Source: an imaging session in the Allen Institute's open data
# Fast motion quiets most of a running mouse's visual cortex but excites many cells in one thin sheet

This mouse ran for an hour almost without a pause, and its primary visual cortex was busy even when the screen was plain grey. Fast-moving stripes switched most of that activity off. Three quarters of the neurons fell below their grey-screen level.

The cells that still responded were concentrated about 244 µm below the surface. There, two neurons in five were excited by their best direction of the fastest motion. Eighty micrometres higher, one in twenty was. Forty micrometres lower, more than nine in ten were suppressed. Slow motion engaged every depth imaged, whereas nearly half of the cells excited by fast motion lay in one thin sheet.

## The circuit and the experiment

Primary visual cortex receives the eye's signals through the thalamus, mainly in layer 4, and passes them up to layers 2 and 3, which feed other cortical areas. Most of its neurons are excitatory and prefer edges of one orientation. A minority are inhibitory, including the parvalbumin, somatostatin and VIP families.

The mouse was a five-month-old female with a calcium indicator, jGCaMP8s, expressed in neurons of all types and concentrated in their cell bodies. Eight planes, each 400 µm square, were imaged at depths from 45 to 323 µm, about eleven times a second. They held 2,406 neurons after possible duplicates were removed. Activity is given as ΔF/F, the percentage rise in fluorescence over a cell's baseline. Zero means a quiet cell, not necessarily a silent one.

The mouse had no task. It watched 1,120 two-second trials separated by one second of grey. Gratings of one stripe width drifted in eight directions. Two blocks varied contrast from 5 to 80% at a drift rate of 1 Hz. Two varied drift rate from 1 to 15 Hz (25 to 375 degrees per second) at 80% contrast. On 29 blank trials the screen stayed grey, and a cell's response means its activity above that blank level. Six minutes of grey divided the session in half. The logged stimulus times ran one second behind the neurons' responses throughout, and all times here assume that one-second shift.

The mouse was running 99.8% of the time, at about 26 cm/s, and covered some 960 m. Everything below therefore describes running cortex. That cortex was reliable: two thirds of its neurons were excited by at least one grating, and the stimulus explained 39% of a typical cell's variation across trials. Running speed added 0.2%.

## Fast gratings suppress most neurons

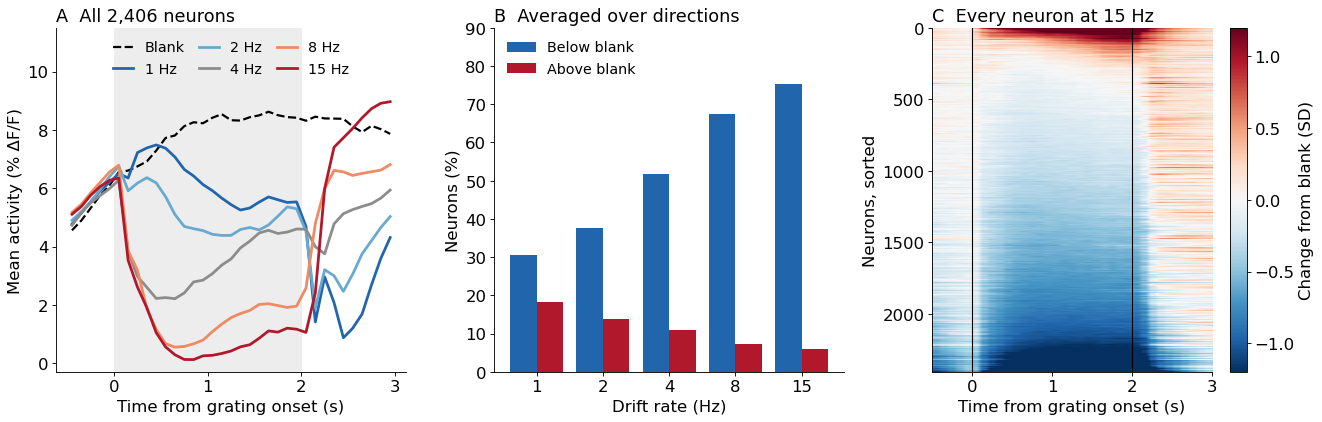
Mean activity was 7.7% on blank trials. It was 6.1% during 1 Hz gratings, 3.4% at 4 Hz and 0.7% at 15 Hz. Averaged over directions, 31% of neurons were significantly suppressed at 1 Hz and 75% at 15 Hz, when only 6% were raised. These were largely ordinary visual neurons: of the cells excited by their best direction at 1 Hz, 63% were suppressed at 15 Hz.

Single calcium transients show what was lost. Over the session the median neuron produced 4.7 clear transients a minute, each about 58% ΔF/F high and 0.27 s wide. The busiest tenth of the cells supplied 26% of them. On a blank trial, 15% of neurons produced a transient. During a 15 Hz grating only 4% did, and the mean rate fell from 6.1 to 1.9 a minute.

Slow gratings acted differently. They lowered mean fluorescence only to about its level on prolonged grey, and left clear transients at least as frequent, at 7.6 a minute. They seem to trade a background of small events for larger bursts in tuned cells, whereas fast gratings remove both.

The fall at 15 Hz was half complete in 0.16 s, too soon for changes in blood flow to explain it. It affected 76% of cells when the surrounding tissue's glow was left uncorrected. The mouse ran at 24 cm/s on both blank and 15 Hz trials. Nor did the fall depend on using blanks as the reference, because 82% of cells were also less active at 15 Hz than during the six minutes of grey.

Mouse visual cortex is known to prefer slower drift than its thalamic input does (Camillo et al., 2020, under anaesthesia). Here the cortex was pushed well below its grey-screen level by the motion it did not prefer. A probable mechanism is that fast input still recruits inhibitory cells after it has stopped driving most excitatory ones. Fast gratings might also reduce a steady drive from the thalamus. Calcium in cell bodies cannot separate added inhibition from withdrawn excitation.

## Responses to fast motion crowd into a thin sheet

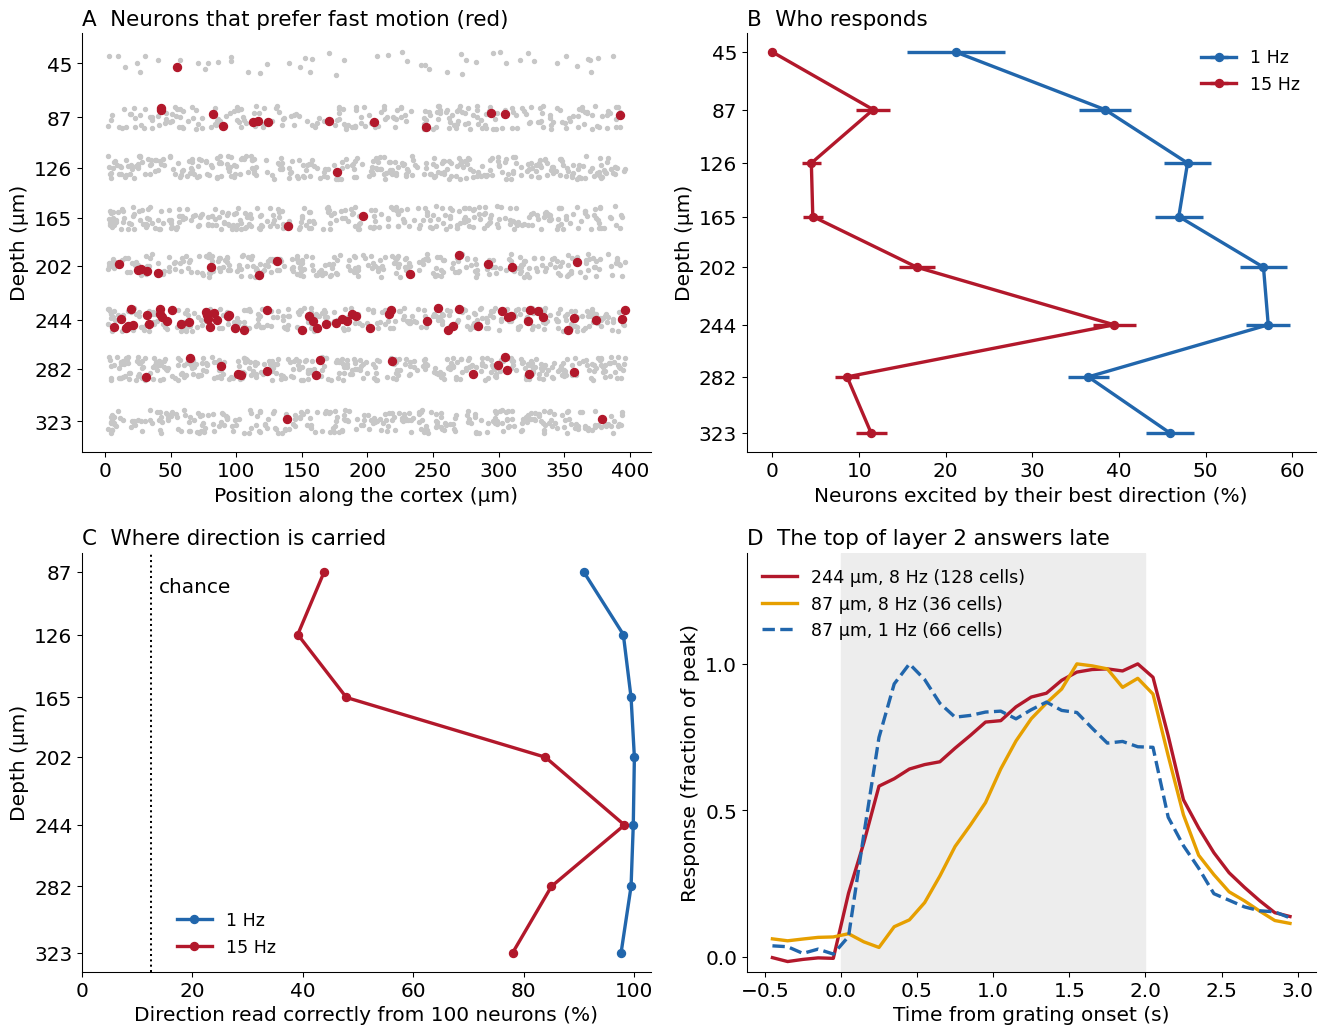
At 1 Hz, between 36 and 57% of neurons were excited by their best direction at every depth from 87 µm down. At 15 Hz the fraction was 5% at 126 and 165 µm, 17% at 202 µm, 39% at 244 µm and 9% at 282 µm. Chance gives about 1%. The plane at 244 µm held 16% of all the neurons but 44% of those excited at 15 Hz.

The sheet did not escape the suppression. Averaged over directions, 68% of its cells fell below their blank level, including some that one direction excited. Directly beneath it lay the most suppressed plane of all, where 93% did.

A smaller set of 104 neurons clearly preferred fast motion, responding more at 15 Hz than to either 1 Hz or the blank. The plane at 244 µm held 57 of them. The planes at 126 and 165 µm had three among 656 cells. These 104 neurons, 4% of the population, produced 1% of the transients on blank trials and 43% during 15 Hz gratings.

The sheet's fast cells were spread across the whole field. Their median response in the best direction was 79% at 15 Hz, against 20% at 1 Hz. They were sharply tuned to the orientation of the stripes and cared much less which way the stripes moved, with selectivities of 0.72 and 0.15 on a scale of zero to one.

Even so, 100 random neurons from this depth identified which of eight directions was shown on 98% of held-out 15 Hz trials. The same number from 87 to 165 µm managed 39 to 48%. The signal was not confined to the sheet, however: the planes at 202, 282 and 323 µm reached 78 to 85%, despite their suppression. At 1 Hz all these depths exceeded 90%.

The sheet appeared in both drift-rate blocks, 34 minutes apart, with 51 fast-preferring cells at that depth each time. The fast cells brightened while the tissue around them dimmed, so they were not borrowing a background signal. The plane scanned at the same instant, at 126 µm, held just one such cell.

Other work finds that responsiveness rises with depth (O'Herron et al., 2020), and that lower layer 2/3 cells receive more layer 4 input, as part of a smooth gradient (Weiler et al., 2022). A peak that falls by more than half within 40 µm on either side is sharper than such a gradient would suggest. Cell bodies were smallest and most numerous at 244 and 282 µm, so the sheet may lie near the border of layers 3 and 4. My guess is that a distinct set of excitatory cells there receives a fast thalamic channel strongly enough to overcome the suppression. Neither the layer nor the input was identified.

## Far from the sheet, cells answer fast motion a second late

A second, smaller group of fast-motion cells sat at 87 µm, at the top of layer 2 (panel D above). At 8 Hz, responding neurons there took a median of 1.05 s to reach half their peak. Neurons in the sheet took about 0.25 s, even those whose responses were no larger. The delay grew on both sides of the sheet, to 0.4 or 0.5 s in the neighbouring planes and about 0.9 s at 126 and 323 µm.

The upper cells were capable of speed. Twenty-eight superficial neurons that responded at both rates reached half their peak in 0.35 s at 1 Hz and 0.95 s at 8 Hz. The delay therefore depends on the stimulus, and a sluggish indicator cannot account for it.

Fluorescence usually kept growing during fast gratings. At 4, 8 and 15 Hz, about 90% of strongly responding neurons were brighter at the end of the grating than near its start, with responses typically 1.5 to 1.9 times as large. At 1 Hz only 55% were. In the sheet the growth was about 1.4-fold, and accumulating calcium could explain much of it. It would not explain why the cells at 87 µm barely responded for the first half second at 8 Hz.

Mouse visual cortex is known to contain neurons that gain sensitivity during a stimulus, an effect attributed to somatostatin cells acting both directly and through parvalbumin cells (Heintz et al., 2022). Fast gratings may similarly impose an inhibition that wears off, gradually releasing the cells that lack the sheet's early drive. A simple relay upward from the deepest cells fits poorly, because they were among the latest.

## The end of a slow grating brings a dip and a bounce

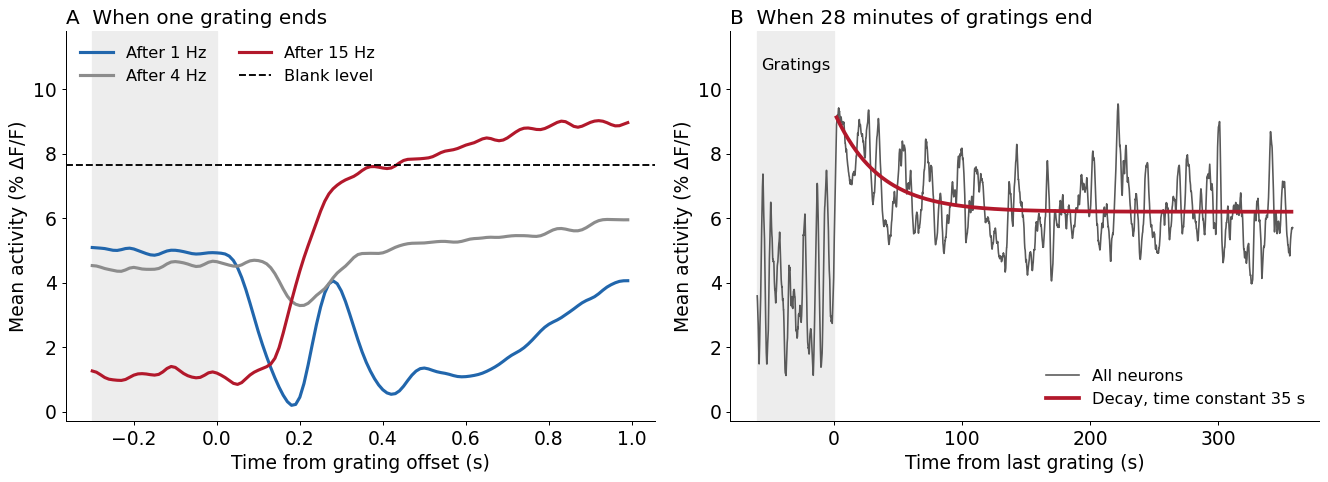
When a strong 1 Hz grating disappeared, the cortex became quieter still. Mean activity dropped from about 5% to nearly zero in 0.19 s. It bounced back at 0.28 s and fell to a second trough at 0.42 s, completing one cycle at roughly 4 Hz. It had not regained the blank level a full second later. The bounce was present on 91% of 212 trials, for every direction and in both halves of the session.

Half a second after the offset, 87% of neurons were below their blank level. Even cells that no grating excited fell further, so this was more than the loss of a visual response. Running speed changed by less than 0.5 cm/s.

Fast gratings left the opposite trace. After 15 Hz the population rose on every trial and regained the blank level in about 0.4 s. The changeover came near 4 Hz, where the offset had almost no net effect.

About 70 neurons, mostly at 165 to 244 µm, were briefly excited by the end of a slow grating, compared with nearly 400 at the same moment after 15 Hz. At the bounce they rose above both their grating and blank levels, from about 5% to 12%, and the same cells did so in both halves of the session. Three quarters of them also responded when the grating appeared.

One guess at the trigger is that slow stripes leave the retina unevenly adapted, so that their removal acts as a new pattern, while fast stripes average out. The bounce could then be a brief visual response riding on a longer inhibition. Alternatively it may be one beat of a rhythm, made by alternating inhibition and rebound in the loop between thalamus and cortex. Visual stimuli are known to trigger time-locked oscillations near 5 Hz in awake mice, especially when the stimuli are familiar (Gao et al., 2021).

## Background activity adapts while tuning holds

When the first 28 minutes of gratings ended, activity on the grey screen overshot (panel B above). It averaged 8.9% from two to ten seconds afterwards and settled to 6.1%, close to its level just before the first grating. The time constant was about 35 s, or 50 s in uncorrected fluorescence. The mouse ran at 22 cm/s both early and late. This decay was seen only once.

Activity also crept upward within both 14-minute drift-rate blocks. During gratings it averaged 1.7% in the first three minutes and 4.1% in the last three, and clear transients rose from 3.7 to 5.2 a minute. The mouse slowed by about 3 cm/s, too little to account for the rise. Even at the end, 15 Hz gratings held activity down to 1.3%.

This is what one would expect if neurons that are held down for minutes become more excitable, or if the synapses inhibiting them tire, although a slow change in arousal could also contribute. It means that blank trials set among gratings overstate the resting level by about a fifth.

Tuning changed little over the hour. A typical neuron's pattern of responses across all gratings correlated at 0.77 between the two halves. Among responsive cells, the best response in the second half was a median 1.01 times that in the first.

## Contrast changes which neurons fire

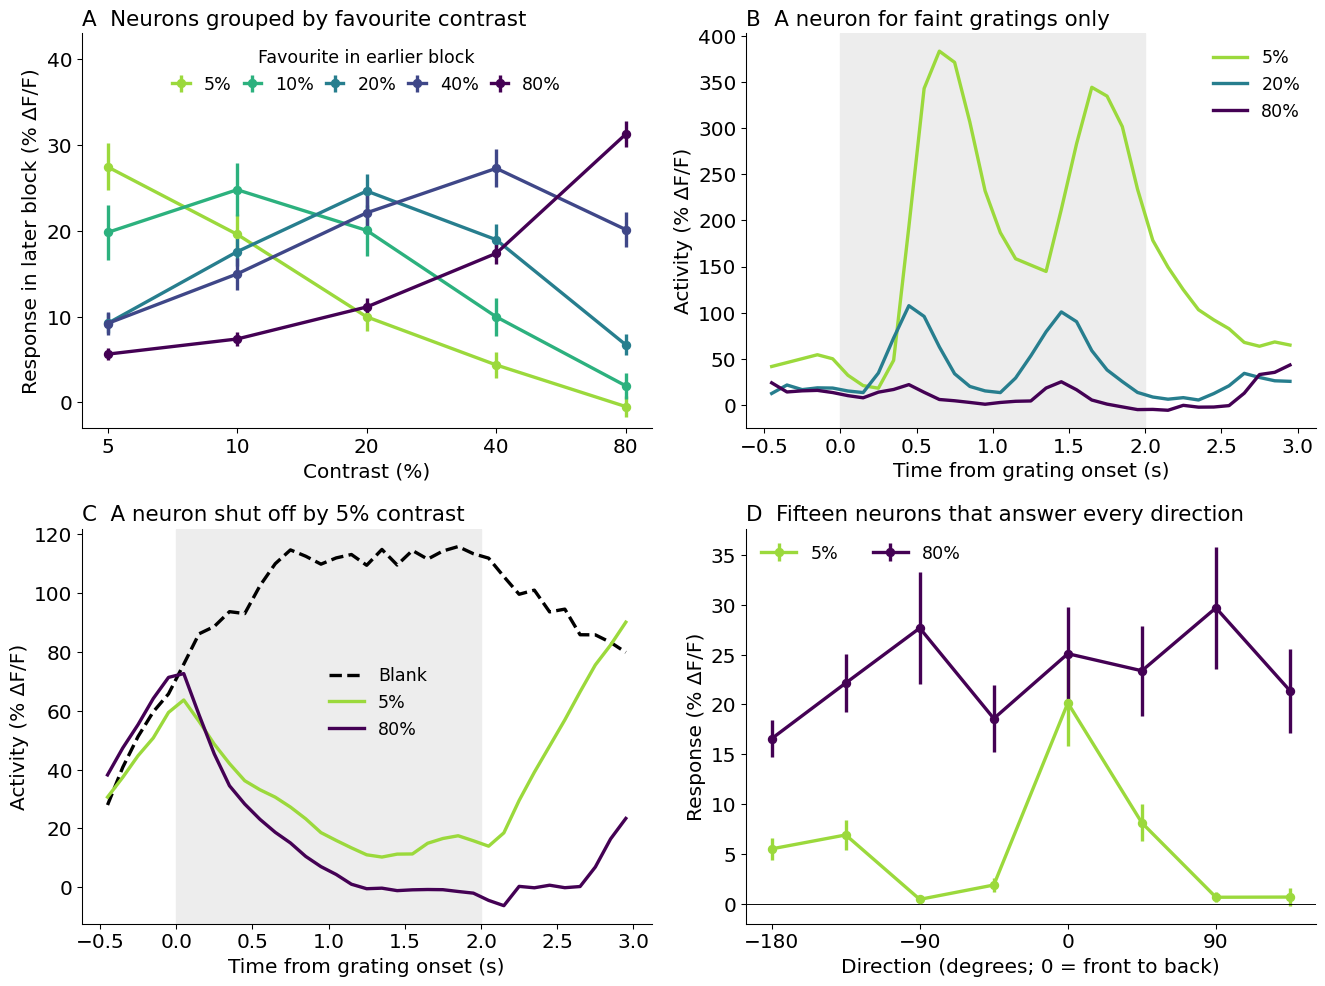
Raising contrast lowered mean activity, from 7.5% at the faintest grating to 5.0% at the strongest, and it shifted the response between cells. Of 1,200 neurons excited in the contrast blocks, only 40% preferred the highest contrast, and 44% preferred 20% contrast or less. The preferences lasted. The 164 neurons that favoured 5% contrast in the first block gave a 27% response to it in the later block, and almost none to the same grating at 80%.

The faintest gratings left mean activity close to the blank level, yet the population signalled their direction correctly on 96% of held-out trials. The exchange of cells was partial: two thirds of the neurons excited at 5% were also excited at 80%.

Among neurons that favoured 5% contrast, 87 preferred roughly front-to-back motion and 39 roughly the reverse, assuming the institute's usual screen arrangement. Front-to-back is the way the world flows past a running animal. This agrees with Millman et al. (2020), who found the same bias in layer 2/3 and, more strongly, in VIP cells. In their account, VIP cells release excitatory neurons from inhibition at low contrast, and somatostatin cells take over at high contrast.

## A few unusual neurons

One neuron at 202 µm gave a 234% response to its preferred grating at 5% contrast, the largest of any cell, pulsing once for each passing stripe. At 80% contrast the same grating left it slightly below its blank level. Strong input may recruit enough inhibition to cancel even a very large response.

Another, at 165 µm, was most active when a grating failed to come. It averaged 107% on blank trials and only 21% during 5% gratings, and every direction suppressed it. During the long grey period it averaged 29%, so its full activity needed grey that followed recent stimulation. Its activity was already rising before the missing grating was due, which favours a rebound from inhibition over a signal of surprise.

At least fifteen neurons, scattered from 87 to 323 µm, did the reverse of the crowd. They were quiet on grey and rose smoothly for every direction of a strong grating, as somatostatin cells might. At 5% contrast they became selective. Twelve of the fifteen preferred exactly front-to-back motion, which gave the group a 20% response against about 1% for vertical motion. The mouse ran no faster on those trials. If these are somatostatin cells, that is unexpected, since Millman and colleagues found that class responsive only at high contrast. They may pool the local excitatory cells and magnify their bias.

These fifteen are tempting candidates for the source of the suppression, but they fit badly. Their response did not grow with drift rate as the suppression did. At 15 Hz they took about 0.8 s to reach half their peak, long after their neighbours had gone quiet. They could help to sustain the suppression, but something faster probably starts it.

## What one session can say

These measurements come from one patch of cortex in one mouse, with no cell types labelled and no measure of eye position or pupil size. The mouse almost never stood still, so the session cannot show whether running creates the background activity that gratings remove. With one stripe width, and only four screen frames per cycle at 15 Hz, speed cannot be separated from flicker rate. The sheet rests chiefly on one plane, and its thickness is known only to the 40 µm spacing between planes. If it is a general feature, a study that imaged at 165 µm and one that imaged at 244 µm would reach very different conclusions about how this cortex responds to fast motion.

